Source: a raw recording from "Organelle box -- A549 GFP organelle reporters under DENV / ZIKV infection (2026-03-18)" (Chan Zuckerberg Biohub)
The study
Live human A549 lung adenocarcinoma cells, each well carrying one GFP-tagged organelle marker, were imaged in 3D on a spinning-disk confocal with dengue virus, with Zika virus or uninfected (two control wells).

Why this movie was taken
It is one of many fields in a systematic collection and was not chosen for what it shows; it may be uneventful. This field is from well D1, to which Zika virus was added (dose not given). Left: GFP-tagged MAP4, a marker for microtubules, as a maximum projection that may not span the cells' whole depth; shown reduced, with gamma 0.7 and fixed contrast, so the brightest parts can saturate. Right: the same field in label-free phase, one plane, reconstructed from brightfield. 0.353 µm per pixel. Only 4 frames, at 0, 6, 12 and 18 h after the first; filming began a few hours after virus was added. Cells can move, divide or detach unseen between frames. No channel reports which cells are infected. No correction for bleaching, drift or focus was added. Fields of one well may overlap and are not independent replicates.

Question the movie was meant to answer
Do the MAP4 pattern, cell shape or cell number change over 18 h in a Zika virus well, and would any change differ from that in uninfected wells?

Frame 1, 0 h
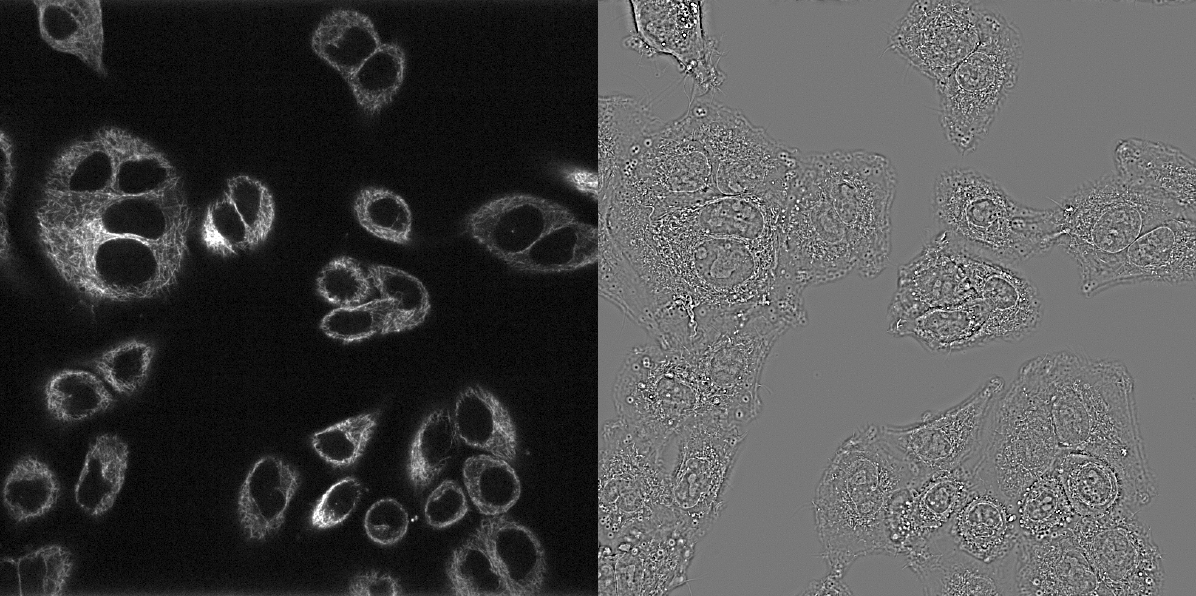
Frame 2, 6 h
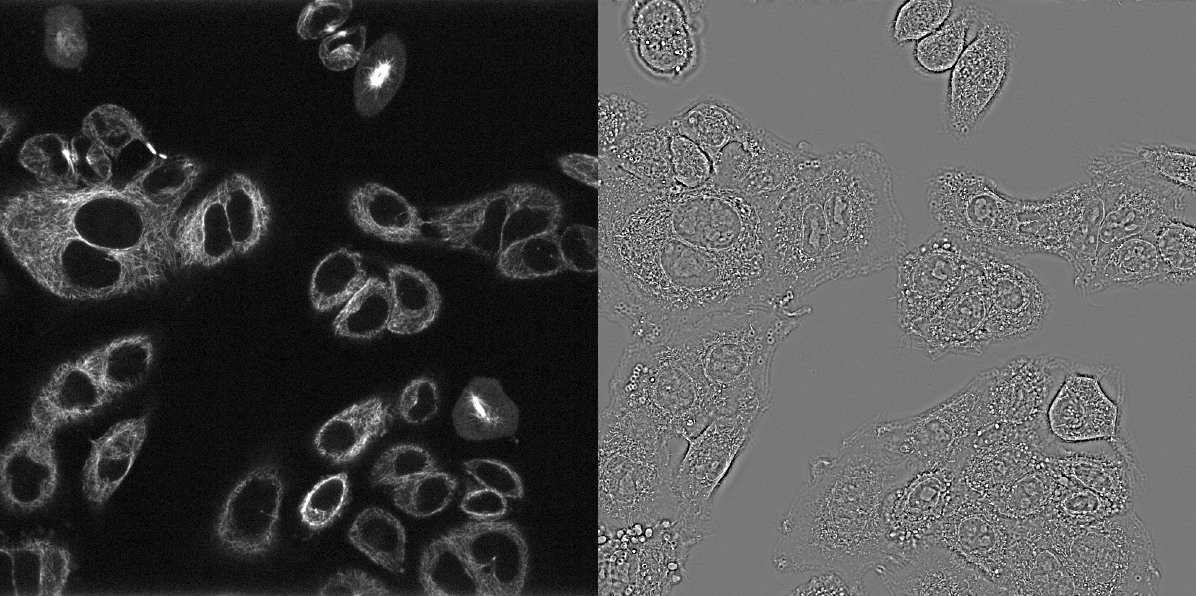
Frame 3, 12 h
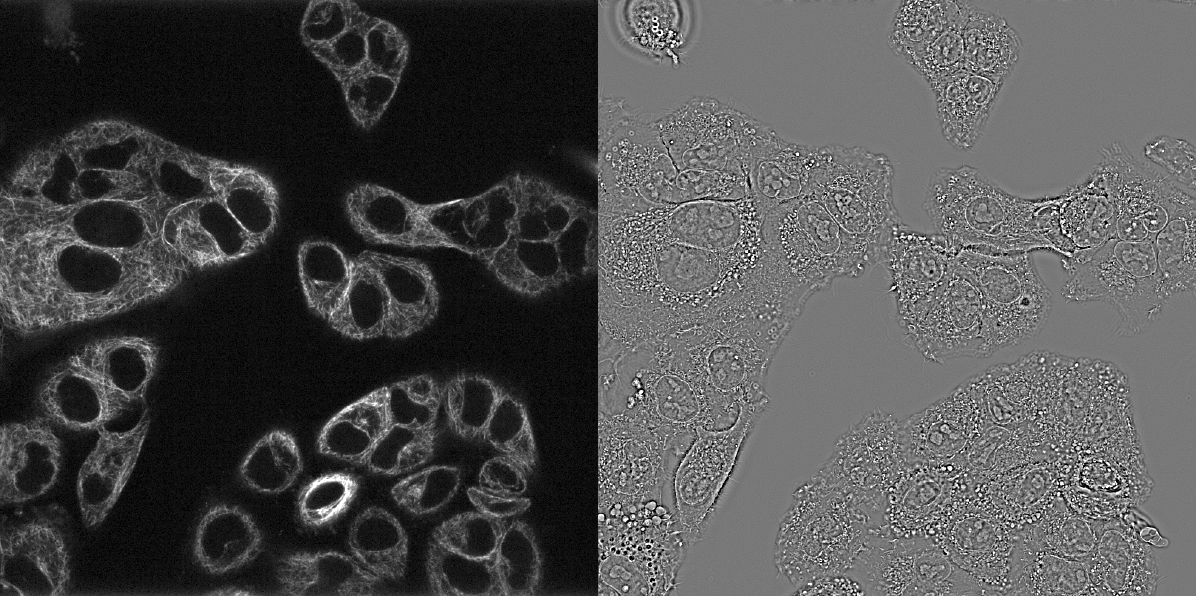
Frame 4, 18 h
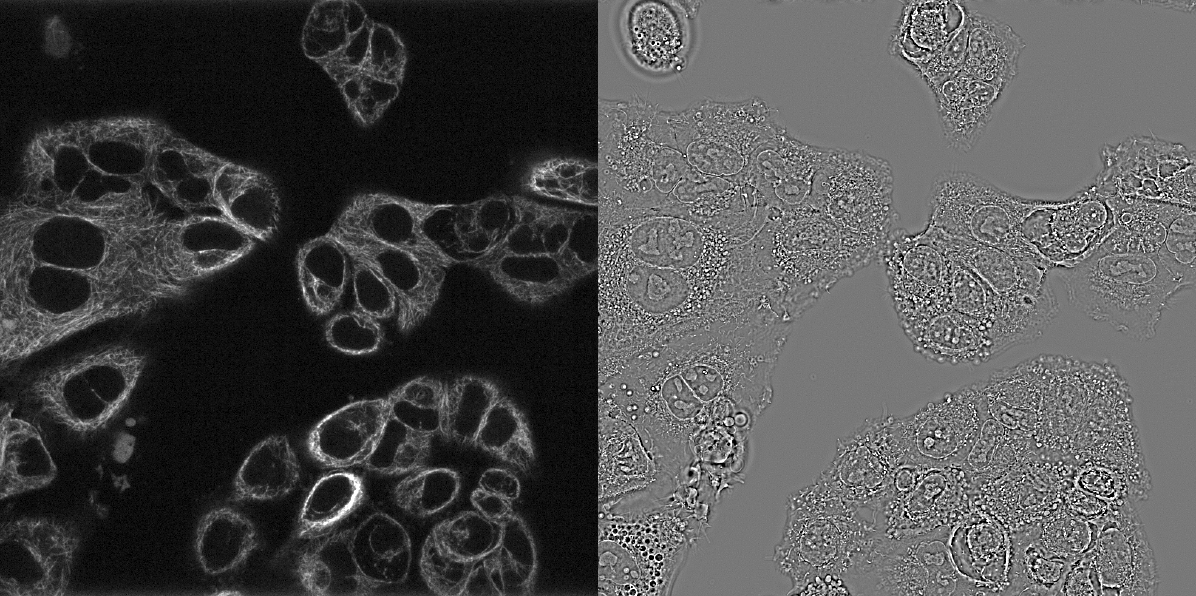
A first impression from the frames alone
Rounded bodies with sharp crescent borders and sparse inner MAP4 arcs appear among spread neighbours. Frames: several cells in crowded groups become rounded bodies with thick, often crescent-shaped phase borders by 18 h. Their MAP4 is thinned to a rim with loose inner arcs, while cells beside them keep dense meshes. Knowledge: an inner cell, a crescent-pressed host and a sharp interface are features of entosis, and a microtubule cage is reported in Zika-infected A549 cells. Inference: cell-in-cell entry, infection-driven retraction, uptake of a dying cell and simple overlap all remain open. The earlier comparison found the same total of sharp borders in both Zika fields at 18 h and less in four uninfected fields, but that measure is non-specific and the fields are few.

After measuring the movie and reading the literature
Clear spaces hollow out cells in Zika well
In two fields of one Zika virus well, about eight cells at 18 hours hold large clear spaces around a compact core, with microtubules reduced to a thin rim and arcs; this looks like the vacuole formation known for Zika rather than one cell swallowing another, but no membrane or virus marker tested it.

What cannot be settled comes first. Telling a vacuole from a swallowed cell needs z-sections and a membrane or nuclear marker; tying it to Zika needs an infection marker and further wells. None is available here, and all Zika evidence comes from two fields of one well.

Within those limits the observation holds. At 18 h about eight bodies, four in each Zika field, show a compact core of nucleus and granular cytoplasm inside a clear zone. MAP4 remains mostly as an outer rim and arcs round the core, while neighbours keep dense meshes. No clear case appears at 0 or 6 h in any of six fields. The small pair in the lower-right group is different: compact cells present since 6 h. The middle-right body is uncertain.

Cell-in-cell entry is not favoured. Three bodies were traced backward, and all three were ordinary single-nucleus cells 6 h before; each still shows one nucleus, with no entering neighbour in the sampled frames. In the main lower-right cell the MAP4-dark fraction rises from 0.31 to 0.59 in about the same outline, and grey level in the clear zone is like its nucleus (20 and 18) rather than its earlier mesh (61). Another cell has several clear pockets divided by strands. I infer large vacuoles inside single cells, at about 70%. Against this, only two of six gap boxes were smooth in phase, and one traced cell fits retraction within a spread lamella equally well.

Shuffled tiles gave 6 of 8 Zika and 0 of 16 other tiles, with two ambiguous; I had seen the frames already. Automatic edge counts agree at 18 h but are confounded by dividing cells. Projection could make stacked cells look nested, yet cannot empty a mesh, and phase changes at the same places.

The nearest paper opened reports Zika-induced vacuoles in neural progenitors and cites the same in HeLa cells, fibroblasts and astrocytes; myoblasts show it too. The primary report could not be opened. Microtubule cages in Zika-infected A549 are known but are dense. What may be left as new is the live microtubule rim and arcs round a clear space. The record has no paper.

One cell in ZIKV_7 had a wide crescent at 12 h and only clefts at 18 h, a hint of reversal; but its mean GFP did not recover (41, then 42), so I give this 12%. The existing 3D stacks, predicted nucleus and membrane channels, and blind counts over all 36 MAP4 fields would be the next tests.

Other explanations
1. Cell centre retracts inside a thin spread lamella, or gap between cells: about 18%. For: cell B and (470,215). Against: A and D keep a MAP4 rim outside the clear zone; A has partitioned pockets.
2. Entosis or cell-in-cell: about 7%. For: round core, crescent. Against: one nucleus, no pushed host nucleus, same cell alone 6 h before in 3 of 3 traced. Not excluded at 6 h steps and one phase plane; five bodies untraced.
3. Uptake of a dying cell: about 2%. Against: cores keep nuclei and follow from live cells.
4. Overlap or rounding only: about 3% for the crescent bodies; probable for the small pair.
Separate question, cause: osmotic, medium or other well effect rather than virus, about 40% not excluded with one Zika well.
Artefact: under 3%. A maximum projection can hide what lies above or below and could make stacked cells look nested; but it cannot make a full-depth mesh dark, and phase, a separate channel, changes at the same places. Gamma and fixed contrast apply equally to all fields. Focus shift could sharpen borders, but neighbours stay textured.

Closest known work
Nearest paper opened: PMC9555206 (passages). Same: Zika-induced vacuoles, there in neural progenitors by electron microscopy, more at 72 h; it cites massive vacuolization and paraptosis-like death in Zika-infected HeLa cells, fibroblasts and astrocytes. Differs: cell type, scale, no live microtubules.
PMC5470047 (Monel 2017), the primary report: tried, not in the open collection; not read.
PMC7508361 (passages): paraptosis-like vacuolation in myoblasts, 48 h; fixed cells.
PMC8699624 (passages): microtubule cage round the Zika viroplasm; dense, no 'vacuol' passage. It also says dengue progresses more slowly, which may explain a clean dengue field.
PMC13288479 (passages): microtubule cage in Zika-infected A549; no vacuole passage.
PMC7349056 (passage): shrinkage and blebbing of Zika-infected A549-derived cells at 4 days.
PMC11581322 (abstract opening): transient vacuolization by BK polyomavirus.
Left as new: only the live microtubule picture (thin rim and arcs round a clear space) in A549 cells, as not found in print in 10 searches.

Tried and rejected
Automatic thick-edge count: also fires on mitoses and debris, including 10 in a control at 6 h. Global drift correction: implausible jumps in some fields, cells matched by eye. Phase smoothness of the gap: clear in only 2 of 6 boxes. My first reading that the middle-right body lacks a clear zone: withdrawn after a check, which shows a pocket on its left. Entosis-flavivirus search returned nothing relevant, and reversible flavivirus vacuoles none; these are search limits, not proof of absence.

